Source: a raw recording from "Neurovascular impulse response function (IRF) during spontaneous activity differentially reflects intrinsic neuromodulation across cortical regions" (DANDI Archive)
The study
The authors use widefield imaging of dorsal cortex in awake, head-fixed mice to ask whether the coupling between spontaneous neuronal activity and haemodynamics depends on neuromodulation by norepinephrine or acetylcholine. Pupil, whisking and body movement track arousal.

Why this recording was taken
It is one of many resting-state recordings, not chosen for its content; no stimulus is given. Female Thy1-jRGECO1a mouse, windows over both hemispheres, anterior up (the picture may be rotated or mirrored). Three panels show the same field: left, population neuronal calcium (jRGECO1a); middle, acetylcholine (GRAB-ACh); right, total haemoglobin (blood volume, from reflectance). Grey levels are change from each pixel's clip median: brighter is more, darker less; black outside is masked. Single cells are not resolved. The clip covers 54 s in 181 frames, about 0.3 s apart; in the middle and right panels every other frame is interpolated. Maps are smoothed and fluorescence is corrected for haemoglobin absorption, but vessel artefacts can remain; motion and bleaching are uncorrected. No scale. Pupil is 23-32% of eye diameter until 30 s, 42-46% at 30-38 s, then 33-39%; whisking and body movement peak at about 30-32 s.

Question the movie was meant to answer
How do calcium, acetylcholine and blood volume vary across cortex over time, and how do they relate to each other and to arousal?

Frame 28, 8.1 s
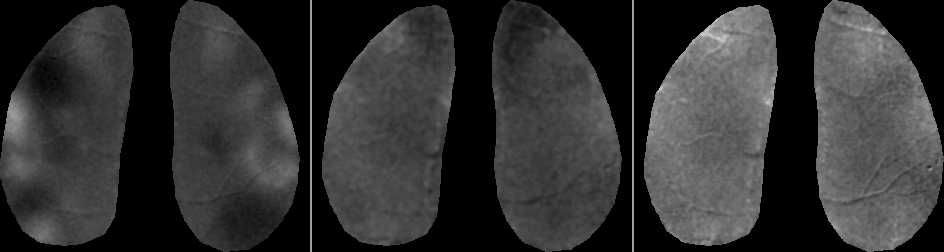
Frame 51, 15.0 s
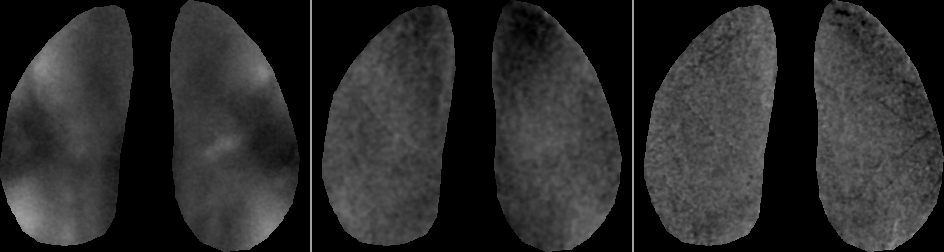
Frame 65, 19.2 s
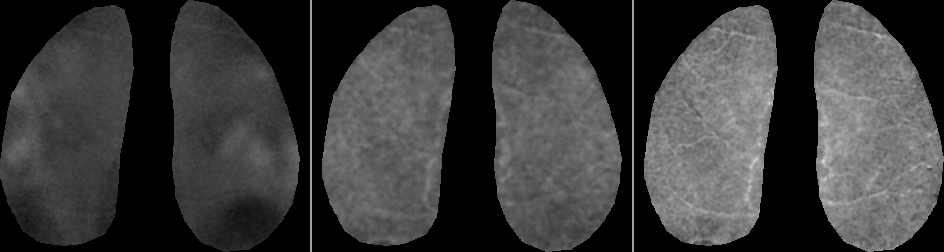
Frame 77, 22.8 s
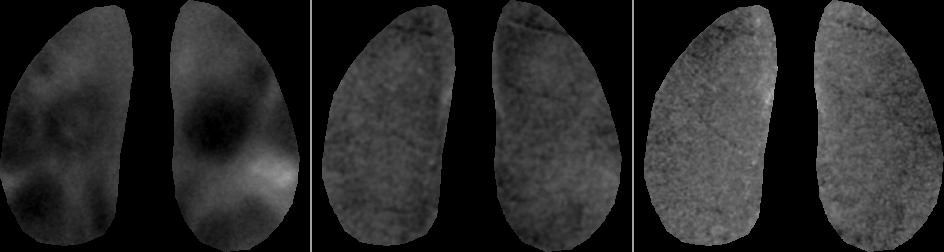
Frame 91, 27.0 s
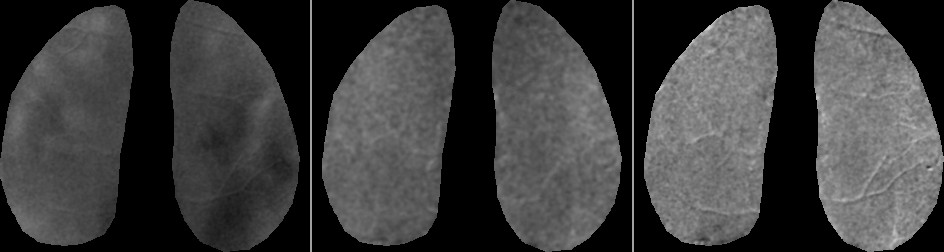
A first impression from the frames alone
Lateral populations repeatedly fire, with the centre depressed, 0.3-1.2 s before a central burst. Seen: lateral firing beside a quiet centre precedes central bursts at 3.0 to 3.3 s, 8.1 to 9.3 s, 22.8 to 23.4 s, 28.8 to 29.1 s, 41.1 to 41.4 s, 42.0-42.3 to 42.9 s, 48.0 to 48.6 s and 53.4 to 53.7 s. The order holds with both small and dilated pupil. The notes treat lateral and central activity as alternating, not as an ordered sequence. Counterexamples exist: lateral firing at 26.1, 39.6 and 46.8 s has no central burst within about 1.2 s. Inference: this could be a behavioural sequence (whisking or orofacial movement, then body movement), or a cortical wave in which lateral activity first inhibits and then releases central populations. Frequent events of both kinds could also produce some of these pairs by chance.

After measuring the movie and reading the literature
No fixed side-then-centre brain firing order found
In a resting mouse, activity at the sides of the cortex preceded central bursts in 29 of 60 cases across three clips and followed them in 26, no more than the 31 expected by chance, so the apparent side-then-centre order is not supported, although a weak or occasional order cannot be excluded.

In resting mouse cortex, population calcium appears as brief local events. In some frames the side margins of both hemispheres light up, in others a central patch. The first reader listed eight cases in which side firing with a quiet centre came 0.3-1.2 s before a central burst, and suggested a behavioural sequence or a wave of inhibition and release.

Two tests that would decide the cause could not be run: alignment to frame-by-frame whisker and body motion, and silencing of lateral cortex. The test that could be run, counting against chance, came out against the order.

Seen: 4 of the 8 cases fit the full description in a fixed lateral region; two more have lateral firing without a depressed centre, and two involve other territory. At 3.0 s both margins are up by about 4% while the centre is slightly below baseline, and one frame later this reverses (16 for similar cases; a check for this one).

Counted: both event types are frequent, so pairs are expected. A lateral-high, centre-low frame preceded 13 of 25 central bursts in this movie, where 14.1 were expected given that the centre is low; pooled over three movies of this mouse it was 29 of 60, with 31.1 expected, and 26 of 60 had one afterwards. A wider lateral band gave 23 of 60 against 24.9. Three one-hemisphere movies from other mice gave 21 of 59 against 18.6, not significant, and are weak tests. The order is above chance in 0 of 6 movies.

Against my reading: several measures in the main movie lean towards the claim without reaching significance: 7 before versus 3 after at a higher threshold (p = 0.10), 13 versus 9.4 expected from surrogates (p = 0.12), and 11 versus 6 with the wide band (p = 0.07 by surrogate). Movie 743 leans the other way. The final test would have caught a sequence on 60% of bursts in 98% of pooled trials, but one on 30% in only 42%. A weak or occasional sequence stays possible.

What repeats is simultaneous: relative to the whole-field mean, margins and centre oppose each other, r = -0.44 to -0.51 in 3 of 3 movies of this mouse, with an anterior-medial spot joining the margins. Mean removal favours negative values; without it they correlate positively. Nor is the centre usually low at lateral peaks (7 of 19, 1 of 17, 11 of 25).

Spontaneous regional motifs are already described; the nearest paper opened is PMC7026117. The dataset record mentions no such order; the paper was not found. Picking pairs from a 54 s excerpt of frequent events is enough to explain the list.

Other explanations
1. Behavioural sequence (face or whiskers, then body) in a minority of bursts: about 12%. For: clear examples at 41.1-41.4 and 42.0-42.9 s, and several non-significant leans in the main movie. Against: 13 of 25 before vs 14.1 expected; 0 of 5 other movies. The needed test, alignment to whisker and body motion, cannot be run: behaviour is given as 2 s means.
2. Lateral activity inhibits then releases the centre: about 2%. For: around lateral-minus-central peaks in the main movie central z is -0.53, -0.76, -0.03, +0.27, but the low point is selected by definition. Against: at lateral peaks chosen without reference to the centre, central z is +0.19, +1.18, -0.08. The needed test, silencing lateral cortex, cannot be run.
3. The patches themselves are motion, vessel or correction artefacts: about 3%. Vessel edges from motion are visible, and motion was not measured by me. Against: patches are broad and left-right matched (r 0.42, 0.21, 0.38 after mean removal).
4. A real order faster than 0.3 s: about 3%; cannot be tested, because only every third frame of the 10 Hz data is in the clip.

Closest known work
Nearest opened: PMC7026117 (passages read), voltage-dye imaging of spontaneous limb and barrel 'sensory motifs' matched to evoked templates. Same: separable spontaneous events in different body regions. Differs: dye, stress question, no fixed lateral-to-central order in the passages read. What is left as new: nothing, because the order is not supported and regional motifs are known.
PMC5328594 (passages read): widefield GCaMP, anaesthetised and awake; diverse spontaneous motifs and seed maps after global-signal removal. Same: zero-lag networks. Differs: spike-triggered maps.
PMC8285666 (passages read): whisker stimulus excites whisker areas and transiently suppresses orofacial cortex in trained mice. Differs: evoked, task-trained.
PMC11136495 (passages read): cortical activity aligned with spontaneous twitch, whisk and walk. Differs: two-photon; no such sequence in the passages read.
PMC10015011 (listing only, a check, not opened): local wave events in wake mouse cortex.

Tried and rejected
Earlier nulls, both imperfect: shifting the whole lateral trace breaks the positive lateral-central correlation and inflates the expected count (main 15.2), while phase-sign surrogates have different burst numbers (22 vs 15 in 741, 27 vs 20 in 743). They disagreed (main p 0.86 vs 0.12), so the within-low-centre shift of a check was run and is the one I rely on. Against the surrogate null, power was uneven: dip-then-burst after all lateral peaks detected by the 'before' count in 80% (main) and 100% (pooled), but 31% and 55% if no dip was added; before-minus-after difference at best 56% pooled; summed asymmetry 0-16% in main, at best 43% pooled. So the symmetric cross-correlation alone proves little. Also tried: raw, drift-removed and mean-removed traces, each hemisphere, several thresholds; burst-triggered maps, no consistent lateral precursor; lateral-triggered maps, only zero lag strong; 0-28 s and 38-54 s separately: +0.28/+0.13 and -0.01/+0.13 at +0.3/-0.3 s.
Data handling: display clipping touches 0.2% of pixels at each end (worst frame 27% at the dark end). Keeping every third frame can hide or scramble faster order. Whole-field mean removal pushes correlations negative. The clip is 54 s of 600 s. Calcium frames are not interpolated, so interpolation cannot create the order.

